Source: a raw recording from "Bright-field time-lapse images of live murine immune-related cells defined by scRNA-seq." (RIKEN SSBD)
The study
The depositors filmed single live mouse cells in bright field (Nikon Ti2-E, 20x objective), then isolated each with an automated cell picker and assigned its type by single-cell RNA sequencing. One set covers three cell lines (T cell, leukemia, hematopoietic progenitor); the other covers primary peripheral blood mononuclear cells (CD4+ T, CD8+ T and B cells).

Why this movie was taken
It is one of many in the primary blood set, collected to pair label-free images of living cells with a sequencing-based identity. This cell was typed as CD4+ T. No treatment, stimulus or control is recorded; medium, temperature and substrate are unknown. There is no fluorescent marker: grey levels are optical contrast and depend on focus. There is one panel and one focal plane, with 30 frames 1 min apart (0 to 29 min). The field is a 32 x 32 µm crop, enlarged 4x (bicubic) from 100 x 100 px to 0.08 µm per pixel, so fine detail is limited by the original 0.32 µm pixels. Contrast is fixed; no frames were dropped or averaged. The crop appears to be re-centred on the cell in each frame (inferred), so travel across the dish cannot be read.

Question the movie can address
What do the outline, size and internal bright-field texture of this cell look like over 29 min, and do they change?

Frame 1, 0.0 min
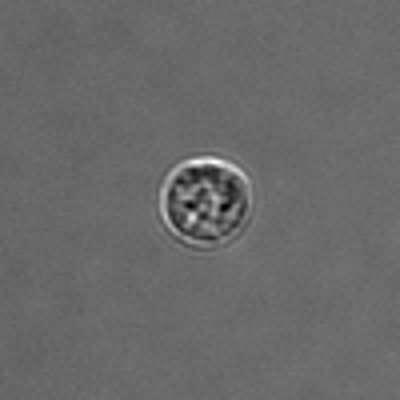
This is a single primary mouse CD4+ T cell from blood, typed by sequencing after filming. A helper T cell in circulation is usually small and quiescent: a nucleus packed with condensed chromatin fills most of it, leaving a thin rim of cytoplasm with a few mitochondria and vesicles. Beneath the membrane, cortical actin, held to it by ERM proteins, keeps the cell round and covered in short microvilli, which are too fine to resolve here. In other work, chemokine or antigen signals on a suitable surface break this symmetry, and the cell forms a leading edge and a trailing uropod. No stimulus is recorded here, so the movie asks whether an apparently undisturbed cell holds its shape, size and texture for 29 min.

The cell now looks unpolarised and intact. It is nearly circular and about 7 µm across, a size typical of a resting rather than an enlarged, activated lymphocyte, with no lamellipodium, uropod or blebs. Its mottled interior probably combines clumped chromatin with overlying organelles, but a distinct nuclear edge cannot be traced, and individual spots depend on focus. The smooth, continuous margin argues against overt late-stage death, though one frame cannot establish viability or whether the cell is attached.

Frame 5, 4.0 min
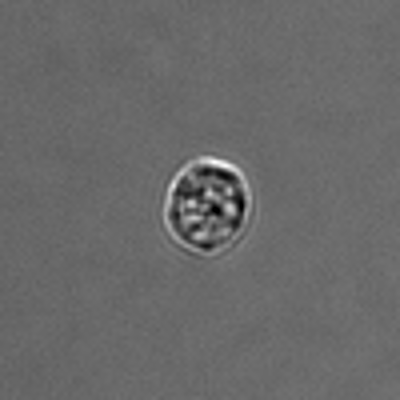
The T cell is not holding a fixed round shape: its cortex deforms within a minute, then partly recovers. By 1 min one flank has broadened slightly, and at 2 min that side pushes out as a blunt, pointed bulge with a fainter margin, probably because it is thinner or lies at a different height. By 3 min the cell has nearly rounded up, leaving only a small bump there, and now it is an oval, slightly longer than wide, tapering at a different pole. The first frame's roundness was therefore a momentary state.

Such brief, shifting protrusions probably reflect local actin assembly or weakened cortex-membrane attachment, countered by myosin II tension. No front has lasted long enough to show stable polarity. A slightly irregular cell rolling in place could also produce these outlines, and rotation or focus may explain why the internal texture rearranges in every frame. Overall size changes little, with no sign of sustained swelling or shrinkage.

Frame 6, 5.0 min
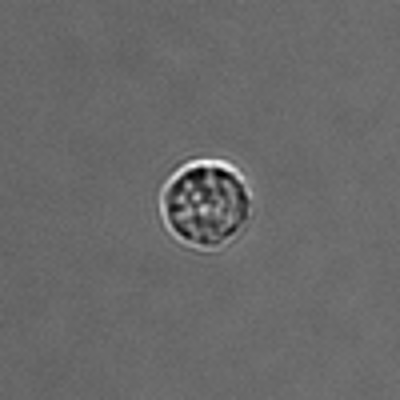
The T cell has rounded up again: within a minute, the tapered pole flattened and the oval became nearly circular, shortening along its long axis while widening across it by roughly half a micrometre each way. Its projected area barely changes, so this looks like redistribution of the same contents rather than swelling or shrinkage. Myosin II tension in the cortex probably pulls the taper back in, although a change in the cell's orientation could contribute. Rounding is incomplete: shallow corners remain, and one flank has a faint, uneven margin, perhaps a weak local protrusion or an edge at a different height.

Inside, the coarse patches give way to small round spots grouped on one side and faint arcs following the opposite margin. The spots could be vesicles or mitochondria crowded beside an off-centre nucleus, but rolling, refocusing or diffraction could also make this pattern. No persistent front has formed.

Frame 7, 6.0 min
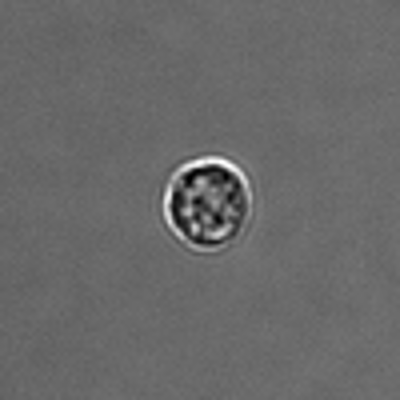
The T cell's cortex has evened out: the shallow corners seen a minute ago are gone, and the weak, uneven flank is now bounded by a continuous, smooth margin. Either a small protrusion there was drawn back by cortical tension, or that edge has returned to the focal height. The cell is now faintly oval, longer by about 0.3 µm one way and narrower by a similar amount the other. That is only about one original pixel, so I would not call it polarisation. Projected area is essentially unchanged.

The interior has changed more than the outline. The cluster of small spots has given way to coarse dark patches and a short crescent lining one pole, possibly cytoplasm between nucleus and membrane. Simple turning within the image plane does not match the new pattern, and wholesale chromatin reorganisation in a minute is unlikely. Rolling out of plane, moving organelles or a focus shift is more plausible.

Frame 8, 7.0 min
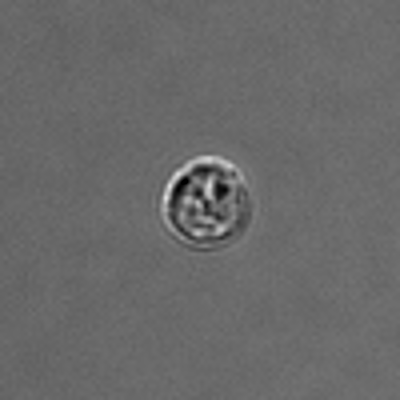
The T cell's smooth outline has broken up: one flank now carries a pale, nearly featureless crescent roughly 1 µm wide outside the granular interior, and a shallow dent has formed on the opposite shoulder. The crescent lies where the margin was already faintest a minute ago. It is probably organelle-poor cytoplasm, either a broad, low bulge where actin pushes the membrane out or where the membrane has lifted from its cortex, or a cytoplasmic cap beside an off-centre nucleus that has rolled into view. The dent could mark local cortical contraction or a fold between two bulging arcs.

The cell is no wider than before within one original pixel, so it has not swollen measurably, and one frame does not make this crescent a stable front.

Inside, a compact dark patch and elongated bands replace the coarse mottling. The rim is also less bright around much of the cell, so focal height has changed. Because this side of the rim has been the dimmest since the start, a focus change alone could make the weak margin look one-sided, although it would less easily clear the granules from a strip 1 µm wide.

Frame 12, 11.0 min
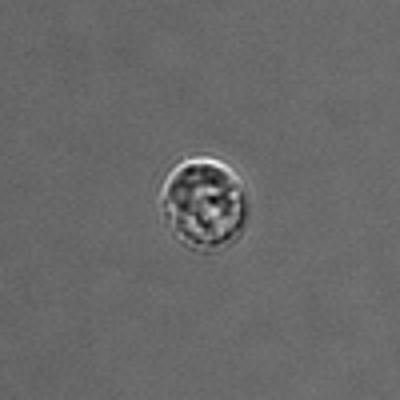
The T cell keeps breaking symmetry without settling on a front. The pale crescent on its flank shrinks by 8 min and is gone by 9 min, as is the dent opposite, leaving the cell nearly round. At 10 min a neighbouring pole tapers into a blunt, low-contrast bulge; now that taper has shortened, and the weak margin lies next to it as a narrow, uneven fringe outside the granular interior. The soft spot thus appears to travel around the perimeter. Short-lived actin-driven ruffles or small blebs, each pulled back by myosin II, could do this, but so could one irregular region carried around as the cell turns.

Turning gains some support inside: a pale band with a dark patch beside it remains recognisable from 7 to 9 min, tilting in the direction the weak margin later shifts. The pattern is then lost, perhaps through rolling or organelle movement. Diameter stays near 7 µm, so there is no sign of activation-like enlargement or of shrinkage.

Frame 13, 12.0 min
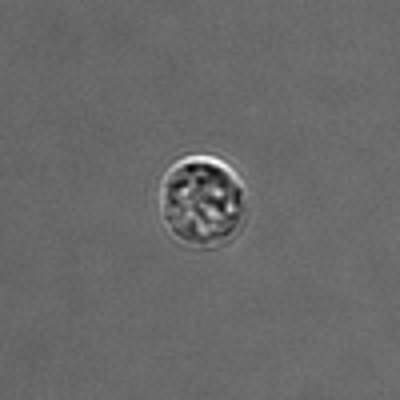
The T cell has drawn in or smoothed over its latest soft spot: the narrow, uneven fringe is gone, and a continuous margin now bounds that flank. The weak region has not clearly reappeared elsewhere. A shallow corner on the opposite shoulder, already faintly present a minute ago, is now sharper, perhaps a small fold or bulge, but it is near the resolution limit. Diameter is unchanged within about a pixel, so the cell has regained a rounder shape without measurable swelling or shrinkage.

Inside, a dark oblique bar and the pale patch beside it may stay in place right of centre, while the rest of the interior, including the side nearest the lost fringe, resembles the previous minute no more than it resembles unrelated minutes. If the bar is the same structure, the cell has not turned far, which weakly favours local retraction by cortical tension over the fringe being carried round. The rim is also more evenly bright, so a change in focal height could contribute.

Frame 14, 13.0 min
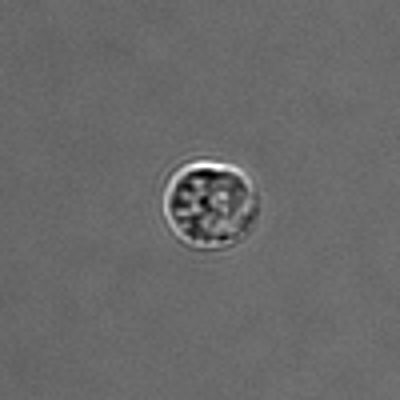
The T cell's cortex has given way on a new side. Just below the shoulder corner, the flank now bulges as a low crescent up to about 1 µm wide. The bright margin curls inward there and continues as a pale line, leaving a darker, weakly bounded strip outside it. This is probably a thin ruffle, bleb or fold at a different height, and the corner may have been its first sign. A shallow dent beside the same shoulder could be local contraction or the junction between two bulging arcs.

The cell has widened toward the bulge by about half a micrometre and shortened across it by nearly as much, so its projected area barely changes. The weak spot lies opposite the fringe lost by 12 min, which fits a fresh site better than one region creeping around the edge. However, the internal pattern is largely new, now with a smoother zone beside the bulge, so rolling remains possible. A stronger rim elsewhere suggests some focus change. There is still no lasting front.

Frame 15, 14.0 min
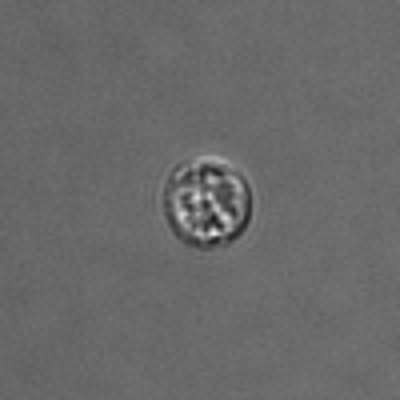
The T cell has drawn in the flank that bulged a minute ago, and a low, pale cap about 3 µm across now stands out at the neighbouring pole. It has narrowed by roughly 0.4 µm and lengthened toward the cap by slightly less, so its contents again seem redistributed with little net size change. Cortical tension probably pulled in one side while actin assembly or weakened membrane attachment let another yield, although tilting could shift the outline similarly.

Most of the rim has reversed from bright to dark, with a pale line inside it, so the cell's height relative to focus has changed and its new texture says little about its contents. The 13 min bulge had this same edge pattern, which favours a margin at another height over a thin ruffle. The cap keeps a bright edge, but this pole has been the brightest part of the rim all along, so its height cannot be judged from that. A dark spot and a smooth zone resemble those seen a minute ago, yet the interior as a whole matches the previous minute less well than any earlier pair of frames, so the extent of turning stays open.

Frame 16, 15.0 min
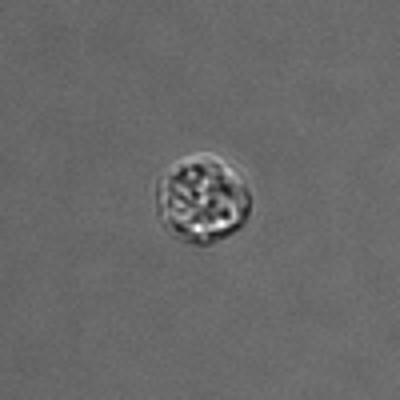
The T cell's cortex is now yielding at several places at once. The cap at its pole has persisted and widened to roughly 5 µm along the margin, while pale strips up to about 1 µm wide have appeared outside the granular interior on both flanks, and a small blunt point has formed at the opposite pole. The outline is angular, as if several low bulges meet at shallow corners. Actin-driven ruffles or membrane partly detached from its cortex could produce these clear, organelle-poor margins; bulges on so many sides do not define a front.

The cell is about 0.5 µm wider and hardly shorter, but the faint margins leave open whether its projected area has grown at all. Any small gain could come from flattening or tilting without a volume increase.

The rim is darkest along the lower right, as in most earlier frames whatever the cell's outline, so this lopsidedness probably comes from oblique illumination and is not evidence of tilt. Inside, the smooth zone has given way to oblique bands and dark spots, leaving partial rolling possible.

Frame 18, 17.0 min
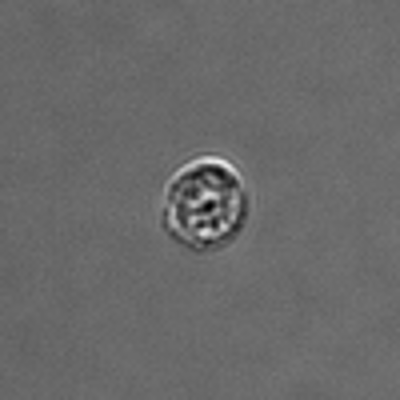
The T cell has pulled in most of its scattered bulges and become a slightly tapered oval. By 16 min the strip on its left flank and the blunt point at the lower pole are gone, leaving a pale crescent about 1 µm wide at the upper right shoulder. By 17 min that crescent has also gone, while a small notch marks the left flank and a low, blunt corner has re-formed near the lower pole. Cortical tension probably retracts weak sites as others yield, so no front persists.

Width falls by roughly 0.5 to 0.9 µm over the two minutes, depending on where the faint margins are drawn, while length dips and then recovers, which fits redistribution or brief flattening better than swelling.

From 15 to 16 min the interior keeps much of its pattern, including a pale arc along the lower margin and a small dark ring with a pale centre, turned by only about 10 degrees. The outline therefore changed on every side while the contents barely turned, which favours real cortical movement over rolling in that minute. By 17 min the pattern is largely lost. The rim is bright along the upper pole and dark along the lower, as through most of the movie so far, so this is probably oblique illumination; the notch, where the two meet, may be partly optical.

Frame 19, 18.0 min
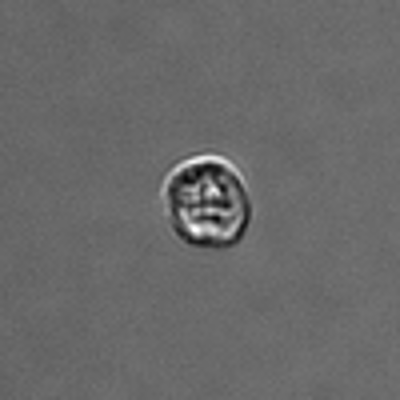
The T cell's cortex has smoothed out its latest irregularities. The blunt corner near the lower pole has been drawn in and replaced by a broad, flattened base, while the lower right shoulder has filled out. The cell is about 0.3 µm wider and slightly shorter, a change close to one original pixel. That fits cortical tension flattening one weak site while the contents shift sideways, with no clear net swelling; a small tilt would look similar.

The left notch is gone, although the bright upper and dark lower rims still meet near there. The notch was therefore probably not just a result of that optical transition. A faint, pale margin remains on this flank, perhaps a low bulge or an edge at another height.

Inside, two roughly parallel dark bars lie above a pale band along the lower margin. They are not wholly new: the lower bar sits where a pair of dark spots lay a minute ago, and the upper one near the earlier dark centre, so the same structures may have merged optically as focus changed, with only modest turning. Organelles or a folded nucleus could contribute, and refocusing or a small roll explains the sharper bars more easily than chromatin reorganisation.

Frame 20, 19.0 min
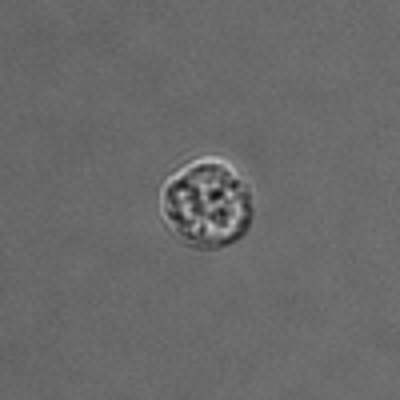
The T cell's cortex has become uneven again, with a low dome at its upper pole set off by a flattened shoulder on the left and a small notch on the right. Just below that notch, the bright margin fades into a faint, pale bulge under 1 µm wide. Local contraction probably pulls in the two shoulders while weaker stretches of cortex yield between and beside them, although edges at different heights could exaggerate the notch.

The base that looked flat a minute ago has rounded out behind a weak margin. The left flank's faint margin is now a continuous edge, suggesting it was a real boundary lying at another height. Width and length differ by no more than about one original pixel, so measurable swelling is absent.

Small spots and a compact dark centre replace the parallel bars. Contrast has dropped throughout the cell, so refocusing or rolling explains this better than internal rebuilding. The dome is too new to count as a front.

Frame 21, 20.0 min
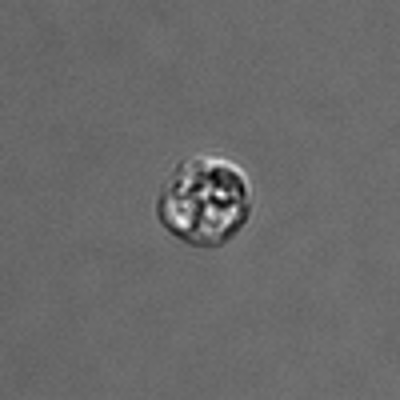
The T cell's cortex has swapped its weak and taut sites. The notch at the upper right shoulder has filled out and the faint bulge below it is gone, leaving a smooth arc continuous with the former dome, which has not become a front. On the upper left shoulder, flat and sharply bounded a minute ago, a faint, broken fringe now extends about half a micrometre outward, with a small spot inside it. This is probably a small ruffle, bleb or fold where actin pushes or the membrane is loosely held, although part of the margin may lie at a different height.

The base is flat again and meets a straightened lower right edge at a blunt corner. Width and length stay within about one original pixel, so this is redistribution without measurable swelling.

Inside, contrast has risen sharply: a dark cap lies beneath the smooth arc, with a bright spot and dark bars below. The lower left rim has turned dark, so tilting or refocusing probably contributes more than internal rebuilding.

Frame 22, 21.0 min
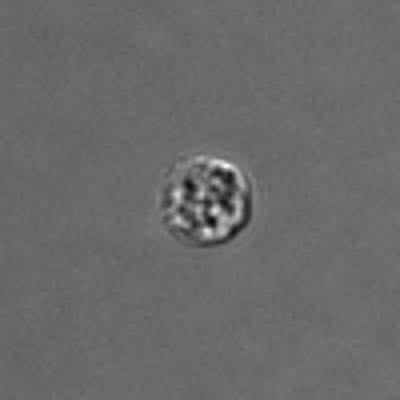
The T cell has relaxed toward a circle, but its weak margin has spread instead of being drawn in. The blunt corner at the base has softened into a curve. The faint, broken edge that covered only the upper left shoulder a minute ago now runs down the whole left flank to the lower left, which had been straight and sharply bounded. Loosely held membrane or shallow ruffling along that side could produce this, but so could a flank at a different height. The rim's dark stretch has left the lower left and now lies along the right and lower right, where it has been in most earlier frames; this return to the usual lighting pattern says little about tilt now, although the exception a minute ago may have been a brief one.

Width and length stay within about one original pixel, so the cell has not measurably swollen or flattened.

Inside, the dark cap and bars have broken into many small spots, leaving only a dark remnant beneath the upper right arc. Vesicles, mitochondria and clumped chromatin could all contribute, but rolling or refocusing remains likelier than internal fragmentation, and the spots alone are not evidence of dying.

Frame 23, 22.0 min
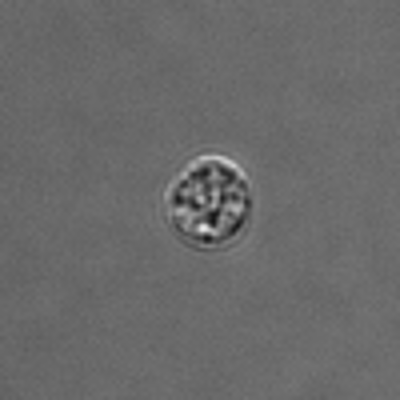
The T cell has drawn in or flattened the weak margin along its left flank. The upper left shoulder, ragged a minute ago, is now a continuous, nearly straight edge ending in a shallow corner on the left. The cell is narrower by roughly 0.4 µm, mostly from that side, with little clear change in length. Cortical tension pulling back loosely held membrane would do this. The rim has also brightened along the left, however, so a change in focal height could have sharpened that edge without any retraction.

A pale band just outside the dark rim at the base could be a thin clear margin, but could equally be a diffraction fringe, so I would not call it a new protrusion.

Inside, a bright spot near the base and the dark patch beside it resemble a pair seen a minute ago, but the likeness is within what unrelated minutes can show, so it does not argue for or against a roll. Elsewhere, dark patches now lie mainly near the periphery, perhaps organelles or peripheral chromatin, though refocusing could also produce this pattern.

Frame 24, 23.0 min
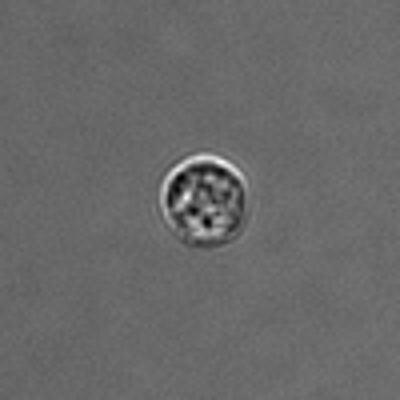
The T cell has rounded its left side: the nearly straight upper left shoulder and its shallow corner have filled out into one smooth arc, with no clear margin left outside the granular interior there. Cortical tension spreading evenly along a slack stretch of membrane could do this. The bright rim now runs from the upper right shoulder well down the left flank, however, so focus probably contributes to the cleaner edge. Width and length stay within about one original pixel, again without measurable swelling.

The base is now broad and slightly flattened, and its dark edge lies where the pale outer band was a minute ago. This could be a thin margin filling out or simply a shifted diffraction fringe.

Inside, a dark spot near the base may persist, but its bright neighbour is gone and a bright oblique streak has appeared beside the left flank. In-plane turning cannot easily explain both, so rolling out of plane, organelle movement or refocusing remains possible. No front has formed.

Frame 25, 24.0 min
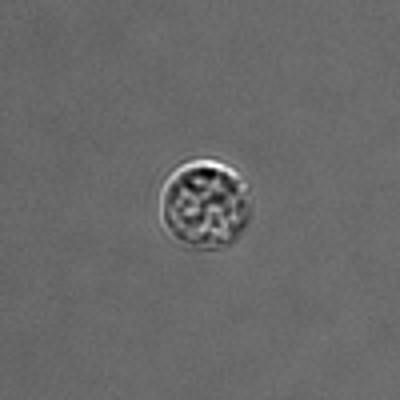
The T cell's cortex has yielded on its right flank, where a faintly bounded bulge up to about 1 µm wide now lies outside a pale inner line, just below the upper right shoulder. The bright margin ends there in a small bead, perhaps a fold, ruffle or tiny bleb seen edge-on. Local actin assembly or membrane lifting from its cortex could produce this, although a flank at a different height would look similar. The bulge resembles the one at 13 min, but with orientation unknown it need not be the same patch of cortex.

The cell is about 0.4 µm wider and slightly shorter, reversing the narrowing at 22 min without measurable swelling. A pale strip inside a thin, dark edge at the flat base may be clear cytoplasm or diffraction.

Inside, the oblique streak and basal dark spot are gone, replaced by branching pale bands and a dark bar beneath the upper pole. Such wholesale change again favours rolling or refocusing over internal rebuilding.

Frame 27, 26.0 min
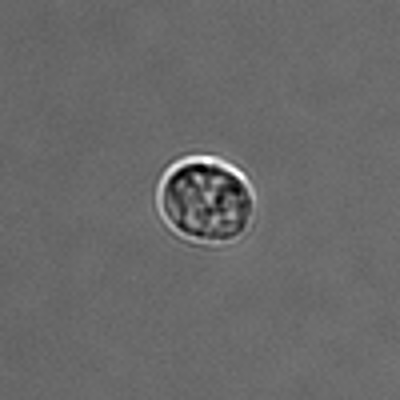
The T cell has pulled in its right-flank bulge and then made one of the largest shape changes of the movie so far, spreading into a smooth, slanted oval. By 25 min the bulge and its bead are gone, leaving the cell slightly taller than wide, with a pale, uneven cap at the upper pole and a straightened lower left edge. By 26 min both are gone and the long axis has swung to run from upper left to lower right, with a flattened upper right shoulder. Cortical tension probably draws in each weak site as another side yields, but an irregular cell rolling over could show the same change of axis.

From 25 to 26 min the cell widens by roughly 0.6 to 1 µm and shortens by up to about 0.4 µm, and its granular interior widens too, so the change is not only a thicker fringe. Its projected area appears about a tenth larger. The bright rim is at its thickest and now nearly encircles the cell, however, so part of that gain is optical, and flattening or tilting could supply the rest without a volume increase.

The interior at 26 min resembles that at 25 min no more than unrelated minutes do. An oval one frame old, without a ruffled front or a uropod, is not established polarity.

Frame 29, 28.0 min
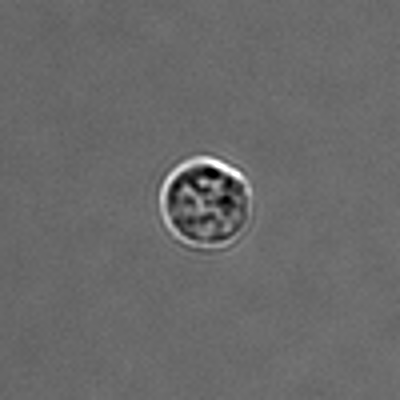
The T cell has lost its slanted oval and briefly put out a small knob on its right flank. At 27 min the body is nearly round, and a dark, stubby projection under 1 µm long sticks out just below mid-flank, where the bright margin is interrupted. By 28 min it is gone. It could be a small bleb or short actin-supported protrusion that was drawn back, but a released vesicle or passing particle would look the same.

The upper right shoulder is now flatter and ends in a sharper corner, perhaps local contraction or a fold. Compared with 26 min, the cell is about half a micrometre narrower and slightly taller, with little change in projected area, so its contents again seem redistributed. The oval was not the start of lasting polarity.

Inside, a dark patch lies beneath the upper pole throughout, but a dark band has accompanied the bright rim there in many frames, so it need not be one structure. Another dark patch right of centre cannot be followed with confidence from 26 to 28 min. The lower rim fades then returns, so focus also contributes, and the texture does not settle how far the cell turned.

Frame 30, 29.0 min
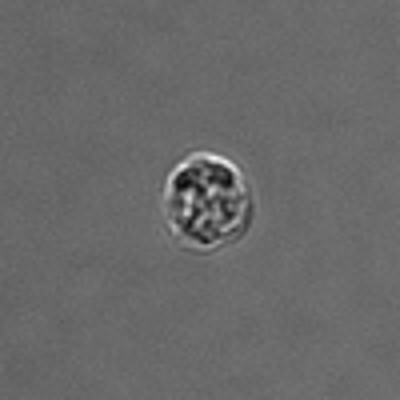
The T cell ends the movie with its cortex yielding again. The flattened upper right shoulder has filled out, its sharp corner is gone, and a dark crescent up to about 1 µm wide now lies outside a bright inner line on the lower right. As at 13 and 24 min, this is probably a shallow bleb, ruffle or fold, or a flank at another height; that side of the rim is the darkest in most frames, so the optics may also favour seeing weak margins there. The lower left margin has become faint and broken, so a clear front is still absent.

The cell is about half a micrometre taller and slightly narrower, which fits redistribution or tilting better than swelling. Two dark patches beneath the upper pole and bright spots on the left replace the earlier texture. The rim has weakened too, so rolling or refocusing probably contributes.

Over 29 min, the cell stays near resting size while its outline and texture keep changing, without lasting polarity, activation-like enlargement or overt disintegration. Measured against the faint fixed background, its centre shifts about 1 µm from minute to minute yet stays within 2 µm of one place, so it neither crawls away nor rolls any distance, although turning on the spot remains possible. Restless cortical mechanics fit this best for the outline.

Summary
A circulating CD4+ T cell stays small and round because a thin, myosin-tensed actin cortex encloses a nucleus that fills most of the cell. This cell stayed about 7 µm across, but its margin kept changing. It was nearly circular at 0 min, bulged at 2 min, became a tapered oval at 4 min and rounded up by 5–6 min. A pale, organelle-poor crescent appeared at 7 min and was gone by 9 min, and a ragged fringe at 11 min was lost by 12 min. Bulges followed at 13–16 min, with several sites yielding together at 15 min; by 17 min the cell was a tapered oval. Later weak margins came and went, the cell spread briefly into a slanted oval at 26 min, a small knob showed at 27 min, and a new crescent was present at 29 min. Local actin assembly or membrane detachment, countered by cortical tension, probably drives these changes, but turning, tilting or focus shifts could produce some of them. No lasting front or uropod formed, unlike a CD8+ T cell filmed in the same study, which kept long processes and a ruffled edge. The cell's centre stayed within 2 µm of one place.

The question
The movie answers this partly. It clearly shows an outline that changes: nearly circular at 0 min, fringed at 11 min, tapered and notched at 17 min, flat-shouldered at 22 min and bordered by a crescent at 29 min. The changes are small, with a long-to-short axis ratio averaging 1.08 and never above about 1.17. Size shows no sustained trend; projected area varies by about 4% around its mean and tends to look larger when the rim is bright, so part of that is focus. Most width and length changes are half a micrometre or less and reverse; the largest are a narrowing of 0.5–0.9 µm from 15 to 17 min and a widening of 0.6–1 µm from 25 to 26 min. Volume cannot be measured from one plane. Texture stays coarse and mottled, but its pattern usually matches the next minute no better than an unrelated one. Because the rim also switches between bright and dark, the frames mostly cannot separate internal rearrangement from turning or refocusing. They show neither activation-like enlargement nor overt disintegration, and one cell cannot define CD4+ T cells generally.

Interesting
1. The cortex yields at changing sites, and most bulges last only one to three minutes. From 15 to 16 min the outline changes on every side while the interior pattern turns only about 10 degrees, the best sign that the margin itself moves. This could be an unpolarised cell testing its surroundings, or mild blebbing from handling stress. In cytotoxic T cells short of Arp3, a bleb grows in about 19 s and retracts in about 32 s [PMC7028084], so frames a minute apart would miss whole blebs. I am fairly sure the outlines change, but unsure of the cause. Fast imaging of labelled F-actin and membrane, with Arp2/3 or myosin II inhibitors and a viability dye, would help separate these.

2. Bulges with a pale inner line recur on the right side at 13, 24 and 29 min. They could mark a persistently weak patch, but the rim is bright above and dark at the lower right in almost every frame, and other CD4+ cells filmed in the same study show a similarly fixed lopsidedness. Oblique illumination therefore probably makes weak margins easiest to see on that side, so my confidence in a real patch is low. Labelled ERM proteins and centrosome, followed in 3D, would show whether the same patch returns.

3. The interior pattern is usually lost within a minute, yet it is clearly carried over from 7 to 8 and from 15 to 16 min, with turns of about 10 degrees. The cell thus sometimes holds nearly still and at other times turns on the spot, refocuses or rearranges. Turning or refocusing seems likelier than chromatin reorganisation, with moderate confidence. Z-stacks every few seconds with DNA and mitochondrial dyes, comparing loose with gently immobilised cells, would test this.

